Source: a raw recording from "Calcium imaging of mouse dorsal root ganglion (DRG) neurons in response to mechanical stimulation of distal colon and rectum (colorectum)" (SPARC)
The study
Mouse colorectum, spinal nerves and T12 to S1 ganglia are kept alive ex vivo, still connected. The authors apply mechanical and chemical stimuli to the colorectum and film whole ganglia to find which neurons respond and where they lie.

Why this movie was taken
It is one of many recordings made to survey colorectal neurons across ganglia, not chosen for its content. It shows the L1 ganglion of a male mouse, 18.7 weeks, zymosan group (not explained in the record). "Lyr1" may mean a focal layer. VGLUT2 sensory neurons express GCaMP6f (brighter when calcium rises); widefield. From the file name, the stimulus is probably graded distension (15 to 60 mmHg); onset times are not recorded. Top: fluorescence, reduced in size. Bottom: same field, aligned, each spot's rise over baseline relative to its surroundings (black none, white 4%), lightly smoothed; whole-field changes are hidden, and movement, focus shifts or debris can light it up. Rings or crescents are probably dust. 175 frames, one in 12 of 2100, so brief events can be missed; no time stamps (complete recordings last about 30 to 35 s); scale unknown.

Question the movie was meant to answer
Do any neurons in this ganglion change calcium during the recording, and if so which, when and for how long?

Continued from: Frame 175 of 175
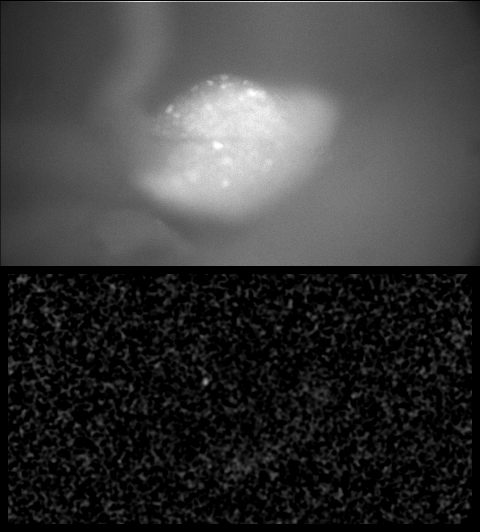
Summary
The L1 ganglion holds sensory somata wired to many targets, only a few of them colorectal. Spikes from a stretched ending can invade the soma and open calcium channels; GCaMP6f brightens, then fades as calcium is cleared. Assuming the usual recording length (about 0.2 s per frame), the ganglion was quiet at first, with weak flickers in one small dome neuron near 5 to 7 s. The ganglion was then pulled aside four times, for about 5 s each with 1.6 s between, each pull roughly twice as far as the last: frames 33 to 55, 65 to 88, 97 to 120 and 129 to 153. Four 5 s pressure steps are the published protocol for this kind of preparation [PMC6513768], so the pulls probably mark graded distension, though no pressure signal confirms it. During the first pull a mid-ganglion neuron burst twice and the dome neuron loaded calcium steeply. The dome neuron cleared after release, while the mid-ganglion neuron burst once more. Neither answered the second or third pull. About 2.6 s into the fourth the dome neuron fired again, more strongly, and began to clear on release.

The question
Largely answered: two neurons changed calcium. The small dome soma rose from about frame 38 to 63 (about 5 s, with an uneven course and a reload at 54) and from 142 to the end (more than 6 s; about a sixth of the peak remains at 175). It is absent at frames 1, 100 and 138. The mid-ganglion soma rose from about 34 to 66 in three bursts peaking near 38, 49 and 62, each about 3% or less. It is a filled spot, its swings do not follow the tissue's position, and a soma at the same place also bursts in two other recordings of this ganglion, so it is a real response. No other focused soma clearly responded; blurred cells and brief events remain untested. The movie cannot show that distension was the cause.

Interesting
1. The dome neuron fired during the weakest and strongest pulls but not the two between, and flickered before the first. Low-threshold colorectal neurons answer all pressure steps and high-threshold ones only the higher steps [PMC6513768], so it fits neither class. Adaptation, slowly building wall tension or spontaneous bursting could explain this; inflammation can promote spontaneous firing in other sensory neurons [PMC11017743], but zymosan's role here is not stated. Test: repeat the steps in shuffled order and without distension, aligned to the pressure trace.

2. The mid-ganglion neuron bursts every 2 to 3 s and went on after the first pull was released. In this ganglion's other distension recording it fired mainly midway through the third pull and again during the fourth, and in the mucosal flow recording it fired late. That suggests an intrinsic rhythm or another target rather than a stretch response. Test: cut or block the splanchnic nerve and see whether the rhythm persists.

3. The dome neuron cleared with a time constant of about 1.2 s after its first burst and about 2.5 s after its second. A larger calcium load or lingering spikes could slow the fall. Test: compare with electrically evoked trains of known length in the same soma.

